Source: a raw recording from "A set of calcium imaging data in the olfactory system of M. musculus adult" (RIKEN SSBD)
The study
The collection uses in vivo two-photon GCaMP imaging of sensory neurons, their axon terminals in bulb glomeruli, and mitral/tufted cells, to compare activity during nasal airflow and during odors.

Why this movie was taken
It is one trial of a series on mechanosensory (airflow) responses, not chosen for what it shows. It films olfactory sensory neuron cell bodies in the epithelium of a living mouse; the site and an unnamed odor are inferred from a folder name. The GCaMP variant is not recorded. Artificial sniffing is inferred at one cycle per 0.6 s. Stimulus times are not recorded; odor onset near 49 s is only an estimate from sampled trials of the series. Both panels show the same 509 x 24 µm strip (0.66 µm per pixel). Top: fluorescence, gray, lightly smoothed. Bottom: dF/F against the 42-47 s mean, blurred 3 µm: black no change, red +18%, yellow +48%, white +90% or more, blue -15%, cyan -30%. 282 frames, 0.106 s apart, each the mean of 3 scans, cover 30.0-59.8 s of a 60 s recording. There is no motion or bleaching correction, and airflow may move the tissue.

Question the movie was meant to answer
Does calcium in the sensory neuron cell bodies change during artificial sniffing or the probable odor period, and if so when and in which cells?

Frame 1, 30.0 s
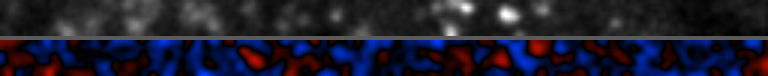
The strip crosses a field of olfactory sensory neuron cell bodies in the nasal epithelium. Each neuron sends a dendrite to the mucus, where its cilia carry typically one type of odorant receptor, and an axon to a glomerulus in the bulb. Odor binding is known to activate Golf and adenylyl cyclase III; cAMP then opens cation channels, calcium-activated chloride channels amplify the current, and the neuron fires. Somatic GCaMP probably reports mainly calcium entering through voltage-gated channels during firing, so it follows spiking with a lag. In other work, many of these neurons also respond to gentle pressure, largely through the same cAMP cascade. The experiment therefore asks which cells respond to rhythmic airflow alone and which respond to odor, probably much later in this recording.

For now the population looks close to rest. A small cluster of somata is much brighter than its dim neighbors, but this could reflect more indicator, better focus or higher resting calcium, and does not by itself show firing. Relative to the later 42–47 s reference, small rises and falls are interspersed across the strip and mostly do not outline whole cells, which fits noise and slight tissue movement better than a coordinated calcium response.

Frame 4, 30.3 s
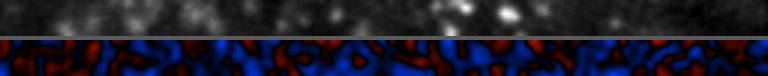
The sensory neurons show no calcium response that can be told from noise over these 0.3 s, about half of one inferred sniff cycle. The bright somata keep their brightness, and the small rises and falls in dF/F rearrange from one frame to the next without staying on any cell. At 30.2 s a weak rise spreads over much of one end of the strip, where few somata stand out, but it is gone 0.1 s later. Somatic calcium and GCaMP typically take several hundred milliseconds or more to decay, so a rise this brief is more likely photon noise in dim tissue or a slight focus shift, perhaps from airflow.

This does not show that the neurons are insensitive to airflow. If sniffing drives a few of them, their slow calcium signal could merge across cycles into a steady elevation, which a baseline taken later during the same airflow would hide.

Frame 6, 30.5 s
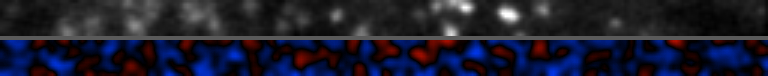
Most of the sensory neurons still show no calcium response over these 0.2 s. The bright somata hold their brightness, and across the dimmer population the small rises and falls in dF/F keep changing place from frame to frame, as noise would.

One possible exception is the moderately bright soma just beyond the brightest one. A rise stays on or beside it in all three frames, strongest at 30.4 s at roughly 20% and weaker by 30.5 s. This slightly qualifies my earlier statement that no rise stays on any cell. The neuron may carry a little more calcium now than in the later reference window, perhaps from a few spontaneous spikes. However, the rise sits toward one side of the soma, so a small displacement since the reference could produce it too.

The recording so far spans nearly one inferred sniff cycle, and the somata have shown no shared rise and fall. One cycle is too little to rule out weak airflow-locked firing.

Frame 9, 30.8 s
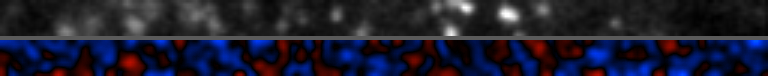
The sensory neurons still show no calcium response over this interval, which brings the recording to a little more than one inferred sniff cycle. The dim tissue repeats its brief rise, more faintly, at 30.6–30.7 s, about one cycle after the one at 30.2 s, while the brightest soma dips by about 5% at 30.6 s. The rise has reversed by 30.8 s, faster than somatic GCaMP normally decays, so this is probably noise or slight movement, perhaps driven by the sniff.

The neuron I singled out earlier, just beyond the brightest soma, is still raised on one side at 30.7 and 30.8 s, but it nearly lost that rise at 30.6 s. Such a dip and recovery fits poorly with smoothly decaying calcium. The elevation recurs in the same place, so slight displacement from the later reference, with noise on top, now looks likelier than a few spontaneous spikes, although a small calcium difference remains possible.

A soma in the dimmer group rises by roughly 10–15% at 30.8 s; it also flickered weakly before, so only persistence would suggest firing.

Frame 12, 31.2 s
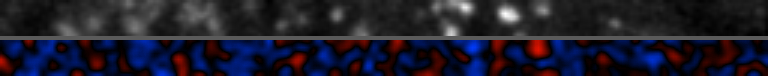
The sensory neuron just beyond the brightest soma still carries the only conspicuous persistent signal, but slight displacement of the tissue now explains it better than firing. Its elevation strengthens to about +17% across the soma at 31.0 s, with a peak near +23%, and stays around +10% at 31.1 and 31.2 s.

The brightest soma is raised on one flank and lowered on the other throughout, as if shifted by about a quarter of a micrometre from its later reference position, and a third bright soma shows the same pair at 31.1 s. A real calcium difference on top of that cannot be excluded.

The dim soma I flagged at 30.8 s loses its rise by 31.0 s and regains only a faint one at 31.1 s, so sustained firing is unlikely. Across about two inferred sniff cycles a weak rhythm is emerging: the dim tissue brightens by about 3% once per cycle while the brightest soma dims. Opposite changes in neighboring structures fit the tissue moving in and out of focus with each sniff, rather than a shared calcium response.

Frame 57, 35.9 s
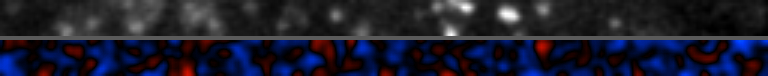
The sensory neurons remain near their reference calcium levels, with no new sustained response in any soma after several more seconds of artificial sniffing. Airflow does leave a mark: once per inferred sniff cycle the dim tissue brightens by about 3% while the brightest soma dims by nearly as much, and a neighboring bright soma brightens as the brightest one dims. Calcium would not usually fall and return in a soma within one sniff, and opposite changes in adjacent cells point to the epithelium moving slightly through the focal plane with each cycle. The broad rise at 34.9–35.0 s, gone by 35.1 s, is a large example of this movement, not synchronized firing.

The neuron just beyond the brightest soma keeps a small average elevation of about 4%, less than its peak near 31 s. It flickers at the sniff rhythm, falling slightly below reference at 34.9–35.0 s and rising again by 35.2 s. At 35.2 s the brightest soma rises on one flank and falls on the other, the pattern expected from displacement. Movement is therefore the likelier source of much of this neuron's signal. A steady airflow response shared with the reference window would still be hidden.

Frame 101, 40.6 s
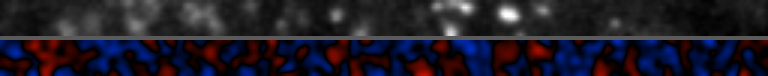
The sensory neurons stay near their reference calcium level, and no soma develops a lasting response across nearly five more seconds, about eight inferred sniff cycles. The bright and dim somata keep much the same relative brightness. The neuron just beyond the brightest soma holds the same small average elevation of about 4%, with brief stronger moments such as 40.5 s, when part of it reaches roughly 15%. That constancy argues against a decaying calcium transient and fits a small, lasting displacement from the reference position.

The sniff-rate rhythm continues, somewhat weaker: the dim tissue brightens by 1–2% each cycle while the brightest soma dims by a similar amount. Its clearest example is a broad rise at 38.6 s with the brightest soma dimming by about 4%; the fainter rises near 39.8 and 40.0 s are barely above noise. These changes are too fast for typical somatic GCaMP decay and opposite in neighboring structures, so airflow is probably moving the tissue rather than firing the cells in step. The population thus looks stable approaching the reference window, though a steady airflow response shared with that window would remain hidden.

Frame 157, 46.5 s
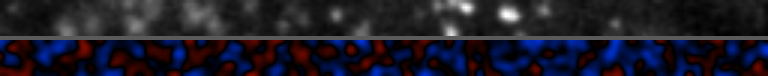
The sensory neurons remain at a steady baseline just before the estimated odor time, with the same bright and dim somata and no lasting calcium change in any of them. The recording is now inside the 42–47 s reference window, so values near zero are partly built in and do not show that airflow has no effect. The neuron just beyond the brightest soma drops from about +4% to slightly below zero around 43–44 s, as the brightest soma settles sideways by roughly 0.1 µm, so slow tissue drift probably explains its earlier elevation.

Brief broad rises in the dim tissue return at 42.1, 43.3, 44.4 and 45.7 s, roughly every second sniff, each with the brightest soma dimming. At 45.7 s that soma loses about 11% on average, up to 17% at its darkest point, and largely recovers 0.1 s later. Averaged over this interval, the dim tissue brightens by about 2.5% at the 0.6 s sniff rhythm and the brightest soma dims by as much. The weaker rise at 46.2 s also falls at the expected phase. Calcium would not usually fall and return in a soma so fast, so each sniff probably shifts the epithelium slightly through focus. The rhythm confirms that artificial sniffing reaches this tissue, but it does not reveal mechanosensory firing.

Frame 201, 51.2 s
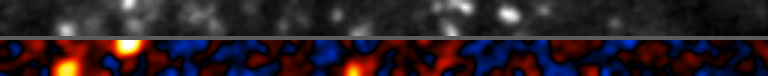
At least three sensory neurons switch on together between about 48.3 and 48.6 s and now hold raised calcium, while most of their neighbors, including the brightest somata, stay near baseline. Their common start fits an odor reaching the epithelium slightly before the estimated 49 s. The strongest cell, nearly hidden at rest, climbs through about +40% at 49.0 s and +70% at 50.0 s to near or above +90% by 51 s. A second, previously dim soma rises more slowly, to about +30% at 50.0 s and +54% at 51.2 s, and a third reaches roughly +35%. A fourth, small spot between the upper and lower bright somata rises by only about 10%; it could be an out-of-focus neuron or a process.

The three main signals build over several inferred sniff cycles on the same cells, as slow somatic GCaMP would during repeated firing. Steady neighboring somata argue against displacement, whereas the broad rise at 50.4–50.5 s, with the brightest soma dimming, is the sniff-linked movement again. That rhythm runs through the onset without a clear change in strength, which gives no sign of a step in airflow, and the same sites switch on within about 0.3 s of this time in three other trials. Such sparse recruitment is expected if only some receptors bind the odor.

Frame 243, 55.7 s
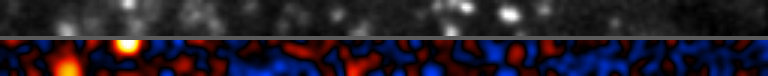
The odor-driven response reaches its peak and begins to decline in every responding neuron. The strongest cell overshoots the +90% ceiling of the dF/F scale, and its fluorescence suggests a peak near +110% at about 52.5 s, easing to roughly +85–90% by 55.7 s. The second peaks near +55% around 51.5–52 s and has fallen to about +40%. The third peaks near +37% at about 51.5 s and has fallen to roughly +15–20%, still above noise. The weak fourth spot, raised by about 9% at 50–52 s, has almost returned to baseline, so the weaker the response, the larger the fraction lost.

This decline could reflect adaptation: calcium–calmodulin feedback is known to inhibit the cAMP-gated channels during sustained stimulation (PMC7198493). Falling odor concentration could also cause it; the odor's end is not recorded. Somatic GCaMP smooths over spikes but usually would not hold the strongest signal this high after one brief burst, so that neuron is probably still firing or clearing calcium slowly.

None of the three shows a clear sniff-by-sniff rise and fall beyond the 2% movement rhythm that non-responding somata share. The brief broad rise at 55.3 s, with the brightest soma dimming, repeats that movement, while the responding cells persist through it. Selective odor activation remains the best reading.

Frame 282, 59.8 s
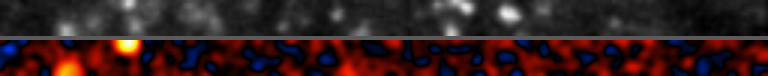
The three main responders are all still above baseline at the end of the recording, more than eleven seconds after their rise began, but all have continued to decline. The strongest neuron falls from about +85% at 56 s to about +70% near 59 s, and the second from about +40% to about +33%. The third drops to about +13%, weak but above its resting noise in most frames. The weak fourth spot is back at baseline. From their peaks, the two strongest keep roughly 60% of their signal and the third about a third.

Such persistence with a gradual fall probably reflects continued odor delivery and repeated firing with partial adaptation, although weakening odor or slow calcium clearance could contribute. Without a recorded odor end or a return to baseline, these cannot be separated. Over these last seconds neither strong responder shows a sniff-by-sniff calcium change that stands clear of noise and of the movement affecting other somata; slow somatic GCaMP could smooth such changes away. The weak, broad rise at 59.8 s resembles earlier brief brightness changes, not wider recruitment.

This trial therefore supports sparse, sustained and slowly declining activation in the probable odor period, while leaving a steady airflow response shared with the baseline untested.

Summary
Olfactory sensory neurons convert odor binding, and in other work mechanical stimuli, into cAMP-driven channel opening and firing (PMC7198493). Somatic GCaMP probably follows that firing through voltage-gated calcium entry, slowly enough to blur single sniffs. From 30.0 s until about 48.3 s, no soma showed a clear, lasting calcium change. A small fluorescence rhythm at the 0.6 s sniff period ran through the field, but dim tissue and the brightest soma changed by about 2% in opposite directions, which fits airflow moving the epithelium through focus. Slow drift probably explains the small early elevation beside the brightest soma.

Three neurons then switched on together at about 48.3–48.6 s. The strongest reached at least +90%, probably about +110%, near 52.5 s and fell to about +70%. The second built over about three seconds to +55% and fell to about +33%; the third peaked near +37% and fell to about +13%. A fourth, small spot among the bright somata rose by about 10% and faded by about 55 s. Most neighbors, including the brightest somata, stayed near baseline, as expected if only some receptors bind this odor strongly enough.

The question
The movie answers partly. It clearly shows calcium rising in three somata, and weakly at a fourth site, in the probable odor period. Three other trials of the same field show the same sites rising within about 0.3 s of the same time, so this is a stimulus-locked response and not spontaneous firing. It begins slightly before the estimated 49 s. Odor is the likely cause: the sniff rhythm continues across the onset without a clear change, though a change in flow is not strictly excluded.

No soma shows a sniff-locked calcium change that can be separated from movement. Steady airflow activation shared with the 42–47 s reference, or begun before 30 s, would be invisible, so mechanosensitivity remains untested.

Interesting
1. The responders start together but decline unequally. The two strongest keep about 60% of their peak at the end and the third about a third, and the weakest site returns to baseline; the three main cells do much the same in the three other trials. Receptors may differ in odor affinity or adaptation, though indicator nonlinearity or calcium clearance could contribute. Confidence in the time courses is high, in the mechanism low. Test with a concentration series, recorded odor timing and cell-attached recording.

2. The strongest responder is nearly hidden at rest, while the brightest somata do not respond. Bright cells may have high resting calcium, more indicator or poor health, or simply lack a suitable receptor. The contrast is clear, its cause unknown; uncorrected detector offset and background also make dF/F sizes hard to compare between cells. Test with a calcium-independent reference fluorophore, an odor panel and forskolin.

3. Each sniff changes the brightness of neighboring somata in opposite directions, in all four trials. Movement is the likely cause, with high confidence in the rhythm and moderate confidence in its origin. It could mask weak airflow-locked calcium signals, the very response the series seeks. Test with a reference fluorophore, volumetric imaging, and trials with airflow stopped and restarted.

